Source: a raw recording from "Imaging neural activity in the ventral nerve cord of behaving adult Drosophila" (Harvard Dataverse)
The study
The authors open the dorsal thorax of adult female flies to image nerve cord neurons by two-photon microscopy while the tethered fly moves on a spherical treadmill.

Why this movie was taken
It is one whole trial of many, collected to learn when Moonwalker Ascending Neurons are active during behaviour. MAN split-GAL4 (VT50660-AD; VT14014-DBD) drives GCaMP6s (cyan, calcium) and tdTomato (red, activity-independent); white is both. Left: x-z cross-section of the neck connective, 0.104 µm/px horizontally, depth vertical (scale unknown). A dorsal and a ventral pair are labelled, but spots are not identified and may include other axons; the fly's left/right is unrecorded. Cyan rising relative to red reports calcium; shared shifts or changes suggest tissue motion, which is uncorrected. Right: infrared side view, one snapshot per frame, so steps and walking direction are not resolved; yellow tint marks pixels that moved; black where video is missing (before 0.8 s). 300 frames, 0.821 s apart, 0-245.4 s, each the smoothed mean of 2 scans. Air puffs at 28.7, 29.9, 33.6, 37.1, 44.6 and 46.0 s; otherwise behaviour is spontaneous. No control group.

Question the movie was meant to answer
Does calcium in these axons change during the trial, and if so, how does this relate to the fly's movements?

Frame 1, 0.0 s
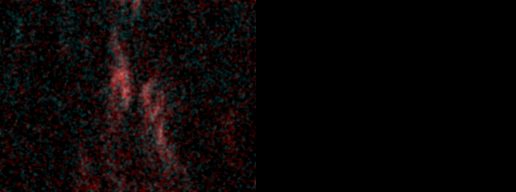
Moonwalker Ascending Neurons have cell bodies in the ventral nerve cord and send axons through the neck connective to the brain, so they can carry signals about body state or ongoing action to brain circuits. Earlier activation work linked them to backward walking, where they assist the descending moonwalker neurons, but activation does not show when they normally fire. This trial asks that. Spikes travelling up an axon open voltage-gated calcium channels, and the calcium that enters binds GCaMP6s and brightens it. Because GCaMP6s decays over about a second or more, and each frame averages two scans, brief bursts would appear as smoothed rises. tdTomato in the same axons shows where they are regardless of activity.

At the start, the axons appear to be at low calcium: two neighbouring profiles near the middle of the connective are dominated by tdTomato, with only weak GCaMP6s mixed in. Their length in depth probably reflects optical blur as well as axon shape. Fainter signal lies above and deep to them, but I can't assign any profile to the dorsal or ventral pair. This is a provisional baseline, since low GCaMP6s does not exclude sparse firing, and without video yet the fly's behaviour is unknown.

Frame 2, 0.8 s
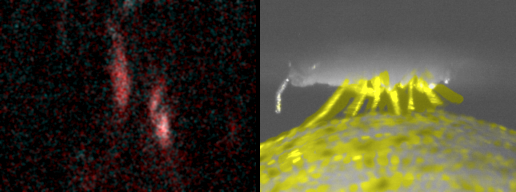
The fly is already moving its legs against the treadmill as the trial's video begins: movement is marked on several legs and across much of the ball's patterned surface, so the legs are probably driving the ball, as in walking. One snapshot cannot show whether the fly is walking forward or backward, or when it started, so the first frame can't be taken as a resting baseline.

The axons show no clear calcium rise with this movement. One of the two central profiles stays dominated by tdTomato. Its neighbour has become more compact and brighter at its deeper end, but tdTomato brightens there along with GCaMP6s, and the profiles have changed shape. That fits the connective shifting as the body moves, bringing the axon into better focus, more than a burst of spikes, though a small calcium rise in that axon can't be excluded. So leg movement alone probably doesn't drive these axons strongly, but this is one moment and GCaMP6s could lag it.

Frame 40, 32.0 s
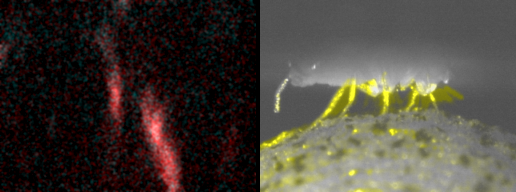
The Moonwalker Ascending axons stay at low calcium while the fly alternates between moving and pausing. Its legs and the ball are moving at 5.7, 11.5, 16.4 and 27.1 s, but from 19.7 to 22.2 s the ball and most legs are still. tdTomato dominates the axons in both states to the same degree, so leg movement of this kind probably doesn't drive them strongly.

The axon profiles look bent or broken in several moving frames and straighter in the pause, which fits the connective shifting as the body moves during each scan.

The first two puffs, at 28.7 and 29.9 s, reach the fly while it is already moving. The frames just after each puff show no clear calcium rise: the axons are dim and spread at 29.6 and 30.4 s, but tdTomato still dominates. Because GCaMP6s decays over a second or more, a strong response should have left a trace there. By 32.0 s the legs are moving with less ball motion, and one axon profile is longer and brighter, but mainly in tdTomato, pointing to displacement or better focus.

GCaMP6s relative to tdTomato was about a quarter higher in the first six seconds than afterwards, so the axons may have begun the trial with slightly raised calcium that then settled.

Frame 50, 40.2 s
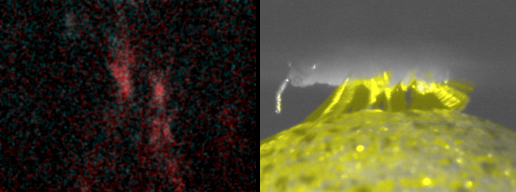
The Moonwalker Ascending axons still show no calcium rise, although two more puffs arrive and the fly keeps moving vigorously. At 33.7 s, just after the third puff, and at 37.8 and 38.6 s, after the fourth, legs and ball move while tdTomato dominates the axons. At 34.5 s ball motion falls although the legs still move; by 40.2 s motion covers the legs and nearly all the visible ball. GCaMP6s relative to tdTomato stays near its earlier baseline in every frame after both puffs, so a response large enough to outlast GCaMP6s's slow decay is unlikely. Both puffs reach a fly that is already moving, and walking direction remains unknown, so backward walking isn't tested.

The connective is probably shifting strongly. Axon profiles bend and appear as extra strands at 36.1 and 38.6 s, as expected if tissue moves during or between the two averaged scans. By 40.2 s the deeper axon has lost much of its tdTomato as well as its GCaMP6s, so displacement explains the dimming better than falling calcium. A small GCaMP6s-rich patch at 36.1 s is gone by 37.8 s; it could be a weak transient or another axon entering the plane.

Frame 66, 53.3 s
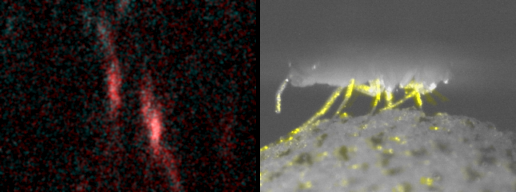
The Moonwalker Ascending axons still give no clear, sustained calcium rise through the last two puffs and into a near-pause. The fly moves vigorously around the puffs: legs and ball move at 44.3, 46.8 and 49.2 s, after weaker ball motion at 42.7 s. By 53.3 s the ball is almost still and the legs move little.

The best candidate for a puff response is at 46.8 s, 0.8 s after the last puff, when GCaMP6s-rich patches appear at the deep end of one axon and deep to its neighbour. The two central axons themselves keep close to their baseline GCaMP6s relative to tdTomato then and in the frames after each puff. The profiles are displaced and broken at 46.8 s, and the patches shift or vanish by 49.2 and 50.9 s. Similar weak patches recur during movement, including before these puffs, so other processes entering the plane are more likely than a puff response; this also weakens a calcium reading of the 36.1 s patch.

In the pause both axons straighten and brighten mainly in tdTomato, probably because the connective has settled back into the imaging plane.

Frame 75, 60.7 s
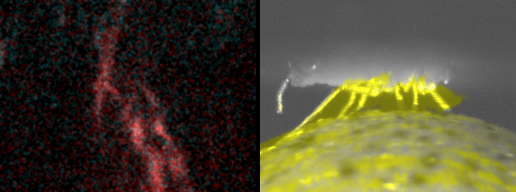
The fly goes from a full pause to vigorous movement without a puff, and the Moonwalker Ascending axons show no clear calcium rise. At 54.2 s legs and ball are still; by 55.8 s, almost 10 s after the last puff, both are moving, and they are moving in every later sampled frame through 60.7 s. This is a cleaner test than the puff period: GCaMP6s stays weak relative to tdTomato both soon after onset and about five seconds into the bout, so starting or sustaining this movement probably doesn't recruit these axons strongly. Walking direction is still unresolved.

The connective probably shifts as the fly moves. The axons form a ring at 55.8 s and doubled strands at 59.1 and 60.7 s, probably the same axons caught at different positions within and between the two averaged scans. Both fluorophores dim as the profiles spread, so the loss of the pause's pale, bright core is not evidence of falling calcium.

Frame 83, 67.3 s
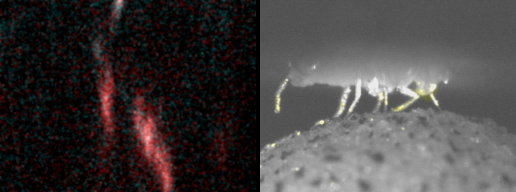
The fly ends a walking-like bout that lasted at least nine seconds in the sampled frames, and the Moonwalker Ascending axons show no clear calcium change with the stop. Legs and ball still move vigorously at 64.8 s. By 66.5 s the ball is nearly still while several legs make small movements, and by 67.3 s movement is mostly limited to legs at one end of the body, perhaps a posture adjustment or the start of grooming.

The two central axons, spread and split during the bout, become compact and straight again within two seconds of movement, as in the earlier pauses. tdTomato brightens strongly, and the pale core in one axon brightens with it, so the connective settling into place explains this better than spiking.

A process at the shallow edge looks richer in GCaMP6s at 66.5 and 67.3 s. Similar pale patches appear nearby during movement at 63.2 and 64.8 s, so another axon entering view is likely, though a calcium rise there can't be excluded.

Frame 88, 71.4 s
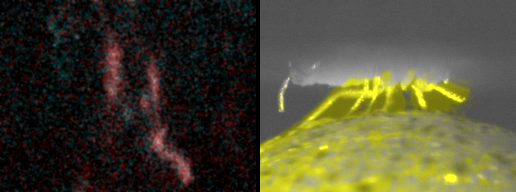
The fly makes a short movement bout, pauses, then starts another, and the Moonwalker Ascending axons show no strong calcium rise with either start. Legs and ball move vigorously at 68.1 s, movement nearly stops by 68.9 s, the fly is still at 69.8 s, and legs and ball are moving again at 70.6 and 71.4 s. No puff precedes these bouts, so they look spontaneous; their direction is unknown.

The pause is informative because GCaMP6s decays slowly: strong firing at 68.1 s should leave a residue at 68.9 s, yet the axons return compact and dominated by tdTomato. Weak GCaMP6s-rich patches beside the deeper axon at 68.1 s are gone by 68.9 s, and similar ones appear at 70.6 s, so shifting tissue probably brings other processes into view.

At 71.4 s the bent deeper axon turns paler: GCaMP6s relative to tdTomato is nearly half above its earlier baseline, beyond the usual frame-to-frame scatter. A weak rise is therefore possible just after this second start, though tdTomato still dominates and the axon is displaced.

The shallow GCaMP6s-rich process is bright again in the stillness at 69.8 s, so it probably belongs to the resting view, rather than entering only with movement.

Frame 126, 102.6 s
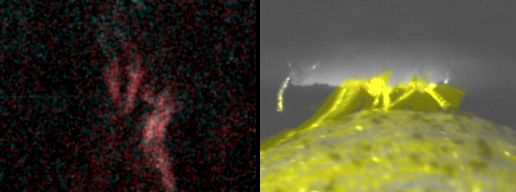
The Moonwalker Ascending axons show their first clear calcium rise of the trial. GCaMP6s jumps relative to tdTomato along both central axons between 85.4 and 86.2 s, more than doubling, and stays high at 87.0 s, somewhat more in the deeper axon. Tissue motion alone is a poor explanation: the deeper axon had a similar bent shape at 71.4 s, yet tdTomato dominated it then. Both axons probably fired together, letting in calcium through voltage-gated channels.

The signal falls from 87.8 s and tdTomato dominates again by about 89 to 90 s, a decay of one to two seconds that fits GCaMP6s after a brief burst. Much weaker rises, mainly in the deeper axon, may occur around 78.0 and 96.9 s.

The fly was nearly still from 80.5 to 82.9 s, apart from something moving at one end of the body. Its legs start at 83.7 s and the ball is fully moving by 84.5 s, so the rise follows movement onset by about two seconds. No puff preceded it. Movement continues to 102.6 s without another comparable rise, so movement alone is not sufficient. Walking direction remains unknown.

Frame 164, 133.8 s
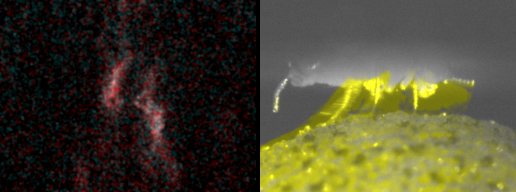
The Moonwalker Ascending axons show a second clear calcium rise, similar in size to the one at 86 to 87 s. tdTomato still dominates both central axons at 128.9 s. GCaMP6s gains in both at 129.7 s, more in the deeper axon, and peaks at 130.5 s, when the deeper axon is GCaMP6s-rich along its length. Displacement alone would not raise GCaMP6s relative to tdTomato in both axons for several frames. The signal stays raised through 133.0 s and is falling at 133.8 s, when the deeper axon is still paler than its neighbour. The slow fall suggests that firing continued or recurred for a second or two after the peak.

The fly has been moving its legs and the ball since about 117 s, so this rise begins some 12 seconds into a bout, not at its start. Vigorous movement at 107.5 and 123.1 s, and through the rest of the bout before 129.7 s, comes without a strong rise; only a weak paling of the deeper axon appears at 118.2 to 119.0 s, soon after the bout starts. Leg and ball motion alone is therefore not enough to recruit these axons.

The ball is also still from 103.4 to 105.9 s and around 112.5 to 115.8 s. At 113.3 s movement is mostly confined to legs at one end, probably a posture adjustment or grooming, and tdTomato dominates in both pauses.

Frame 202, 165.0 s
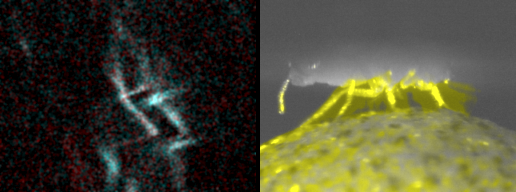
The Moonwalker Ascending axons build to a third calcium rise, stronger than those at 86.2 and 130.5 s. After the last rise has cleared, tdTomato dominates both central axons through 160.0 s. GCaMP6s then gains in both at 161.7 s, and doubles again relative to tdTomato between 163.3 and 164.1 s. It dominates both at 164.1 and 165.0 s, most strongly in the deeper, and a profile deep to them is also GCaMP6s-rich. The axons are compact at 164.1 s, so displacement cannot explain the change; the zigzags at 165.0 s indicate abrupt tissue shifts during scanning. Probably several axons fired together, though the deep profile may be a displaced copy of one of them.

The fly holds the ball still from 147.7 to 156.0 s, moving mainly legs at one end, probably grooming, with calcium low. It drives the ball from 156.8 s, five seconds before the first step of the rise, and an earlier bout from 144.5 to 147.0 s brings no rise. The sharper second step comes as the ball slows, the legs at one end are drawn in beneath the body and those at the other reach out. Firing therefore probably tracks something more specific than walking-like movement, such as an effort or posture change. Walking direction remains unresolved, and the last puff was about two minutes earlier.

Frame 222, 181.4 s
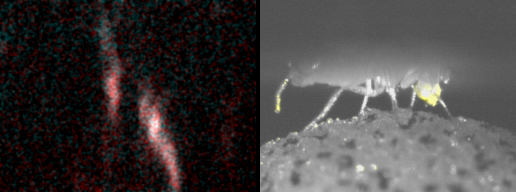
The Moonwalker Ascending axons probably fire in two separate episodes within one period of movement. GCaMP6s dominates both axons from 165.0 to 168.3 s, then falls: at 170.7 s it is still raised, and by 173.2 s it is close to baseline. It jumps again within one frame, nearly tripling relative to tdTomato between 174.0 and 174.8 s, and is strong in both axons at 175.6 s. It remains high at 178.9 s, especially in the deeper axon. There the axon is compact and has nearly the same shape as at 173.2 s, so displacement cannot easily explain the change in ratio. By 181.4 s tdTomato dominates again, but the deeper axon keeps a pale core, so some calcium probably remains to be cleared.

The fly's legs and ball move throughout both episodes and through the fall between them, so the episodes track something narrower than movement, possibly a walking direction or effort not resolved here. At 174.8 s the legs at one end are drawn in under the body and ball motion is less complete, somewhat as at 164.1 s, so an effort or posture change remains a candidate. Calcium is still high as ball motion weakens at 178.9 s and falls as the ball stops by 181.4 s. Only something at one end, perhaps proboscis or forelegs, is moving prominently then, apparently without recruiting the axons.

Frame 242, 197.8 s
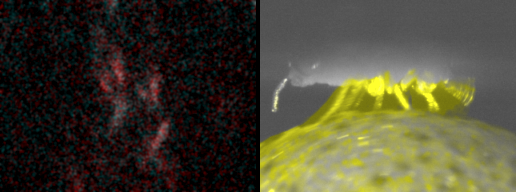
The Moonwalker Ascending axons return to a fuller baseline, then probably show a smaller calcium rise. In the pauses at 187.1 and 189.6 s, the deeper axon keeps nearly its 181.4 s shape but loses its pale GCaMP6s-rich core, so the calcium left from the last episode has cleared by then. The body part moving at one end, perhaps proboscis or forelegs, is active in both pauses while tdTomato dominates, which strengthens the view that this action does not recruit the axons.

The fly's legs and ball move at 183.8 and 192.1 s without a clear new rise. At 194.5 and 195.3 s GCaMP6s gains on tdTomato along the deeper axon, and by 195.3 s in its neighbour too. The deeper axon's looped shape at 194.5 s shows displacement, but that alone explains the ratio change poorly, so weaker firing is likely, about four seconds after this bout began. The ball slows at 196.2 s and is still at 197.0 s, where the deeper axon keeps a pale core; by 197.8 s the fly is moving vigorously again, and both axons are dim, broken and mostly tdTomato-dominated. Walking direction remains unresolved.

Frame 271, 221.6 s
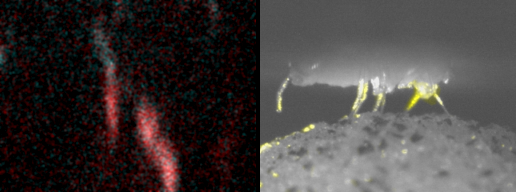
The Moonwalker Ascending axons return to low calcium and show no strong rise from 201.9 to 221.6 s. The fly's legs and the ball move vigorously at 201.9, 210.1, 213.4 and 217.5 s, yet tdTomato dominates both central axons. These neurons therefore still appear to be recruited by something narrower than walking-like movement. A paler segment in the deeper axon at 210.1 to 211.0 s, just after movement resumes, might be a weak transient, but the axons are split and spread then, so overlapping tissue positions could also explain it.

The ball is still at 206.0 and 221.6 s while something at one end, perhaps forelegs, keeps moving, again without recruiting the axons. As legs at that end lift and stretch out from 206.9 to 208.5 s, the two axons shorten and shift toward the shallow side, and GCaMP6s-rich patches appear deep to both. tdTomato still dominates the axons, so these patches are probably other processes brought into view by the shift.

The axons are dim at 206.0 s but long and bright at 221.6 s, mainly in tdTomato. The connective therefore probably does not settle at the same depth or position in every pause, so the ratio to tdTomato is a safer guide than brightness.

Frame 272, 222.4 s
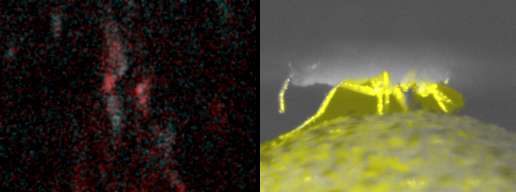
The fly breaks from a very brief pause into vigorous movement within one frame, and the Moonwalker Ascending axons show no clear calcium rise at this onset. It had been driving the ball from about 209 to 220.8 s, and the ball was still only at 221.6 s; by 222.4 s the ball and several legs are moving, one leg is stretched far out along the ball, and no puff has come for almost three minutes. This is therefore closer to a restart than to a start from rest. Walking direction is unresolved.

The connective probably shifts as the body starts to move: both axons shorten and break up, losing much of their tdTomato, as at earlier onsets. The segments that remain brightest are still tdTomato-dominated. Weak patches relatively rich in GCaMP6s appear at the deep end of one axon and deep to its neighbour, much as at 46.8 s and in the pause at 206.9 to 208.5 s, when calcium in the axons was low. They could be the start of a calcium rise, since GCaMP6s may lag a movement this recent. However, they are faint and coincide with displacement, so other processes entering view are at least as likely.

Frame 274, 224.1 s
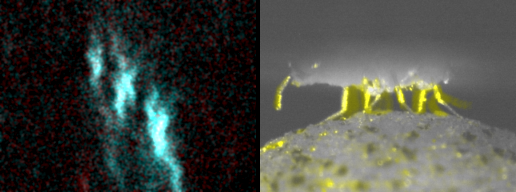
The Moonwalker Ascending axons probably fire together in another strong episode, the largest so far, and here its build-up is visible. At 222.4 s tdTomato still dominates the brightest segments. By 223.2 s GCaMP6s has gained on tdTomato in one central axon, while its neighbour is still mixed and a strongly GCaMP6s-rich patch appears deep to them. By 224.1 s GCaMP6s dominates every bright profile, about five times its resting level relative to tdTomato. The profiles have shifted, and some may be copies of the same axon, but displacement alone cannot explain so broad a change in ratio.

The rise follows the movement onset and is strongest once the ball has almost stopped, with the legs still moving, the outstretched leg no longer extended and the stance compact. The sharp steps at 164.1 and 174.8 s also came with legs drawn in and reduced ball motion. Firing may accompany the abrupt leg action or the braking and posture change after it, with GCaMP6s lagging. In other recordings these neurons were most active during backward walking and when flies pushed on the ball, and less so in forward walking [PMC10076225]; either would fit, but walking direction remains unresolved here.

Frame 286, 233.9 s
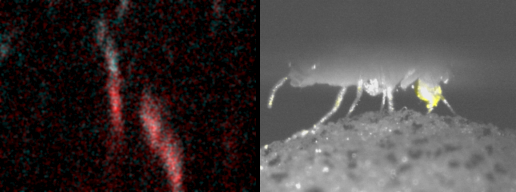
The Moonwalker Ascending axons finish their strong episode and clear calcium over several seconds. GCaMP6s still dominates both at 225.7 s, although the ball has already stopped. By 227.3 s both are paler, by 229.0 s mixed, and at 230.6 to 233.9 s increasingly tdTomato-dominated. From 229.0 s the axons keep nearly the same shape, so displacement cannot explain this late fall; pumps and buffers are probably removing calcium, with GCaMP6s unbinding slowly. Signal at 225.7 s may therefore be residue or continued firing. The shallow end of one axon stays paler, perhaps the GCaMP6s-rich process seen in earlier pauses.

At 227.3 s the fly moves several legs and the ball, shifting from a compact stance to the splayed one it then holds. Calcium keeps falling, so this posture change did not visibly recruit the axons. The structure at one end, probably proboscis or foreleg, moves at 225.7 s with calcium high, but also at 232.3 and 233.9 s with it low, so its movement alone is not sufficient.

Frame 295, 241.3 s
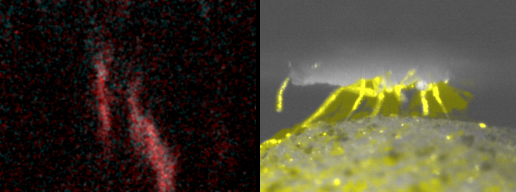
The Moonwalker Ascending axons stay at low calcium through the rest of the pause and into a spontaneous burst of movement. From 233.9 to 238.8 s the fly holds its splayed stance on a still ball, with only the proboscis- or foreleg-like structure moving, and tdTomato dominates both axons. A paler core in the deeper axon at 234.7 s fades without spreading to its neighbour, so it is no clear transient.

By 239.7 s the legs and ball move vigorously, and they still do at 241.3 s, yet tdTomato continues to dominate. The axons shift and spread modestly, but remain traceable enough to compare the two signals. This contrasts usefully with the onset at 222.4 s: there, GCaMP6s dominated 1.7 s after the first moving frame; here, after 1.6 s, it has not risen. Sensor lag is therefore an unlikely explanation, and starting to move is not sufficient for strong recruitment. The two are not perfectly matched: the earlier one restarted an 11-second bout after a pause of about a second and soon braked, whereas this one follows more than ten seconds of stillness. They may also differ in walking direction or effort, which these snapshots cannot resolve.

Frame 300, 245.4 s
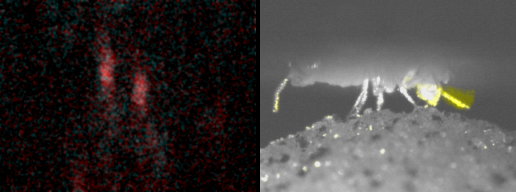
The Moonwalker Ascending axons end the trial at low calcium. The fly nearly stops the ball at 242.1 s, drives it again at 242.9 and 243.8 s, then stops by 244.6 s, when legs at one end are lifted off it and moving, probably grooming. tdTomato dominates both central axons throughout, so neither this restart nor the stop recruits them strongly.

Two GCaMP6s-rich patches, one deep to each axon, are clearest at 244.6 s and faint by 245.4 s, while the central profiles hardly change. Weak transients in deeper axons are possible. However, a similar pair appeared at 147.7 s and from 206.9 to 208.5 s, also with legs lifted at that end and the axons short and shifted toward the shallow side, so this posture probably moves other processes into view.

Across the trial, these axons show five strong transient rises, all while legs were moving or shortly after, whereas many bouts lack one. They probably signal something narrower than movement; whether that is backward walking remains untested in this one fly.

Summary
Moonwalker Ascending Neurons carry signals from the ventral nerve cord to the brain. When their axons fire, calcium enters and raises GCaMP6s relative to tdTomato. From 0 to 85 s the two central axons stayed tdTomato-dominated while the fly walked, paused and received six puffs, with only weak possible rises from 71 s. Five clear rises then followed: from 86.2 s, from 129.7 s, from 161.7 s (strongest from 164.1 to 168.3 s), from 174.8 s and from 223.2 s. A weaker rise was likely at 194.5 to 195.3 s. The first two raised the ratio to tdTomato two- to threefold, the later ones four- to fivefold or more. In the last, GCaMP6s began gaining within about a second of movement restarting, dominated at 224.1 and 225.7 s, and fell over several seconds while the fly moved little. That slow fall probably combines calcium removal with slow GCaMP6s unbinding. Many other bouts, including those from 55.8 s and 239.7 s, brought no clear rise, and the trial ended at low calcium. Body movement probably bent, split and dimmed the axons repeatedly, so the ratio is safer evidence than brightness.

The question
The movie answers partly. Calcium does change: five rises involve both central axons, and displacement alone explains them poorly. All begin while the legs move, but from about one second after a restart to about 12 seconds into a bout, and legs and ball often move without one (60.7, 107.5, 123.1, 213.4, 241.3 s). Across the trial the ratio barely follows ball motion. Walking-like movement is therefore not sufficient; whether some movement is necessary is only suggested. This may be particular to this trial: in two trials from another fly of the same line, calcium rose with many movement bouts and followed ball motion by about two seconds, though the imaged profiles need not be the same axons. The puffs evoked no clear response in any following frame, but all six reached a fly already moving. Walking direction is unresolved, so a link to backward walking remains untested here; elsewhere these neurons were most active in backward walking and ball pushing, less in forward walking [PMC10076225]. Axon identity is unknown, and this is one trial from one fly.

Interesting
1. The two central axons rise together in each strong episode, so they may share input. I am fairly confident of the co-activation, but not that they are a left-right pair. Motion-corrected ratios from identified dorsal and ventral axons would test this.

2. Three of the sharpest steps, at 164.1, 174.8 and 223.2 to 224.1 s, come with legs drawn in and reduced ball motion. Firing might accompany braking, pushing or an abrupt posture change. However, the rises at 86.2 and 129.7 s come in full movement, and other stops (67.3, 244.6 s) lack a clear rise. My confidence is low. Faster imaging with ball velocity and leg tracking, aligned to many stops, would test it.

3. Every clear rise comes after 85 s, and all puffs come before. Recruitment may depend on a slowly changing state, but a few events in one fly could cluster by chance. Suppression by puffs looks unlikely: another fly given 16 puffs showed rises throughout, some within seconds of a puff, and the trials from the fly mentioned above had rises well before 85 s. My confidence is low. Longer trials with randomized or omitted puffs would separate time from stimulation.

